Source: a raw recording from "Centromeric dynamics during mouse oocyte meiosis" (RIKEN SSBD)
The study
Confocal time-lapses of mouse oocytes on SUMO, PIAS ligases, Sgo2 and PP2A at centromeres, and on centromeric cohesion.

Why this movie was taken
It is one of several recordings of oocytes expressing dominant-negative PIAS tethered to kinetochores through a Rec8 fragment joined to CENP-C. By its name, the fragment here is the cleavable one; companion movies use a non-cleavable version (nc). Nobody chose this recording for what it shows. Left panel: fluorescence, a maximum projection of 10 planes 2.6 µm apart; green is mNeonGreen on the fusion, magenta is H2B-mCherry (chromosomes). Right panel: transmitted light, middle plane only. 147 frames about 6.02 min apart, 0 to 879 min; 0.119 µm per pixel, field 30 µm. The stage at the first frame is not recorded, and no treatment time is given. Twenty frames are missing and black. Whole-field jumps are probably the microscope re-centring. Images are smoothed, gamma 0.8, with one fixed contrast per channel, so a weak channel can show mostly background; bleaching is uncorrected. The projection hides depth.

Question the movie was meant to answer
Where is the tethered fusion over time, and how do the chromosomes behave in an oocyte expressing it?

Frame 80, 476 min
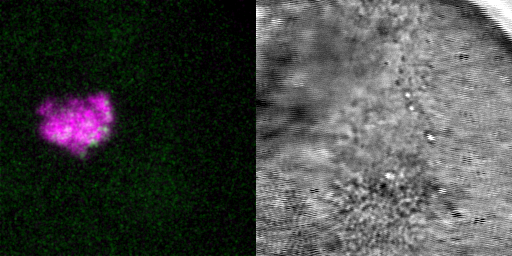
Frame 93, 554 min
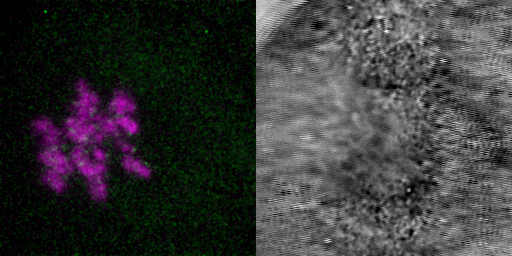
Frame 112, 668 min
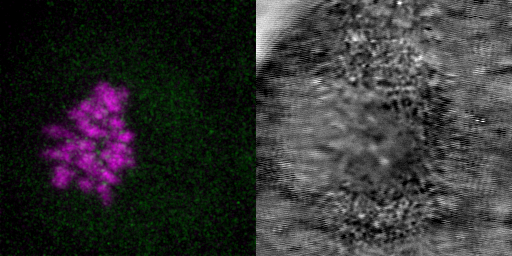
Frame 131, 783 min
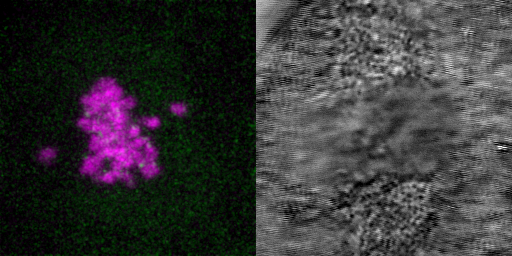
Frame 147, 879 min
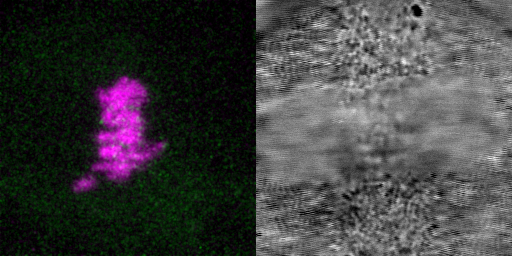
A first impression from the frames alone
Recurrent half-dyad-sized chromosomes on both sides of the forming meiosis II plate. Seen: small bodies lie outside the array at 614-620, 680-686, 722, 747-753, 777-831 and 879 min, on both spindle sides at 783, 801 and 825. By the measurements in the notes, most up to 825 min hold about 1.5-2.7% of the H2B signal, near one chromatid (2.5%) and below a dyad (5%). Established: centromeric Rec8, protected by Sgo2-PP2A, should hold sisters together until anaphase II. Inference: if these are single chromatids, centromeric cohesion failed early for a few chromosomes, the kind of defect the tether was designed to probe. The later values of 3-4% and the projection depth keep intact dyads possible, and one oocyte without a control cannot assign a cause.

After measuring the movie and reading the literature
Half-sized chromosomes stray from the meiosis II plate
In this mouse egg a few chromosome bodies of about half the expected size repeatedly drift away from the forming second meiotic plate; they may be sister chromatids that came apart too early, but the test that would prove it cannot be made on this recording.

Sister chromatids should stay joined at their centromeres until anaphase II. The tests that would show whether they did here could not be made: kinetochores were too faint to count, the original planes are not available, and no opened movie lacks the tether. What follows is about size in a projection.

Small chromosome bodies leave the forming meiosis II array repeatedly, first on one flank, then on both at 783-831 min, and nearly all rejoin it by the end. They are visible by eye, and one is already apart at 524 min.

Meiosis I bivalents, expected at 5% of the signal, measure 5.3%; early meiosis II bodies 4.3%; late outliers 1.9%, with about half the area. Because frames repeat the same bodies, I linked detections into episodes. Seven of nine late episodes never reach 3%. In L43 and L50, with the same cleavable tether, none of 16 stays below 3%. The late bodies are smaller than both in share and area. Against early bodies of the same oocyte, area differs (p = 0.023) but share does not (p = 0.12, only five episodes).

Small bodies also occur in L46 (cleavable, 4 of 8 episodes) and L18 (non-cleavable, 19 of 35). So 2 of 4 cleavable oocytes show them, and the one informative non-cleavable oocyte does. L27 was uninformative.

Could the projection make this? In part. Planes lie 2.6 µm apart, and modelled dimming reaches 0.27-0.56 of best brightness; one L50 body falls from 3.1 to 1.9%, and one track here runs from 1.4 to 4.8%. Dimming less easily explains two bodies staying at or below 2.7% over eight frames here and ten in L46, unless they stay between planes. Late bodies are also smaller than those of L18, so L18 is not a clean match.

Single chromatids are my leading account, about 55%, with wandering intact dyads at about 33%. Cohesion loss is inferred and its cause untested; a paper reports 8% premature separation in young control eggs (PMC5454377).

The record carries no text. The likely source, Ding and colleagues 2018, is known to me through its citation in PMC12436617, which says SUMO and PIAS maintain pericentromeric cohesin after anaphase I. I could not read it. The nearest paper I opened, PMC12618256, already shows single chromatids scattering from the plate in live eggs after REC8 loss. What remains new is small: possible incomplete rescue with a cleavable tether, in one oocyte examined closely and a second that resembles it. Original stacks, kinetochore counts and tether-free controls would decide it.

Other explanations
1. Intact dyads still congressing, dimmed between planes or seen end-on: about 33%. For: shares vary 1.8-fold (median max/min) within late episodes, an L50 body falls to 1.9%, bodies rejoin the plate. Against: area is reduced too; two bodies stay small over eight and ten frames; none of 16 episodes in L43 and L50, same spacing, stays below 3%.
2. Mixture of chromatids and dyads: about 10%. For: 4.8% at frame 135, 3.5% at 136 and 139, and 2 of 9 late episodes reaching 3% or more. Against: the 4.6% object at 134 splits into two small bodies.
3. Fragments, polar-body debris or segmentation error: about 2%. Bodies persist, move, rejoin the plate and are visible by eye.
Cause, if chromatids: residual SUMO inhibition with the cleavable tether, or background premature separation (8% in young controls in PMC5454377). Untestable here; 2 of 4 cleavable oocytes show small bodies and 2 do not.

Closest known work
Nearest opened: PMC12618256 (passages read). Same: single chromatids scatter from the metaphase II plate in live mouse eggs, up to four per egg within 1.5 h of REC8 degradation. Differs: cohesion removed directly, tracked in three dimensions.
PMC12436617 (passages read): single sisters by metaphase II, on spreads, when separase stays active. Same window, other cause.
PMC5454377 (passages read): premature sister separation in 63% of old and 8% of young control eggs. Fixed cells; a background rate.
PMC8629431 (passages read): dyads disjoining to chromatids, live and on spreads, after other manipulations.
PMC8013787 (passages read): metaphase II controls show 20 dyads on spreads. No SUMO result among the passages returned.
PMC6680117 (abstract only): live meiosis II chromosome dynamics and merotely.
Ding et al. 2018: not available, not opened.
Left as new: only the unproven possibility of residual single chromatids with a cleavable PIAS(dn) tether.

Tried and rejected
Kinetochore position from the green profile along each body: signal too weak, profiles alike in presumed dyads and outliers. No conclusion.
Per-frame statistics: p 0.0002-0.0006, rejected as the main test because frames repeat the same bodies; per episode the share difference in this movie is p = 0.12.
Fixed absolute thresholds: shares unstable in dim bodies; used only to split the frame 134 object.
Episode linking: allows gaps of up to three frames and 35 px, and can merge or swap neighbours. Meiosis I episode maxima have a median of 7.3%, above the expected 5%, so taking a maximum biases shares upward and touching bodies are included.
Saturation: at most 143 of over 6000 array pixels late.
Unopened: L25 and L10 (non-cleavable), at the five-movie limit.

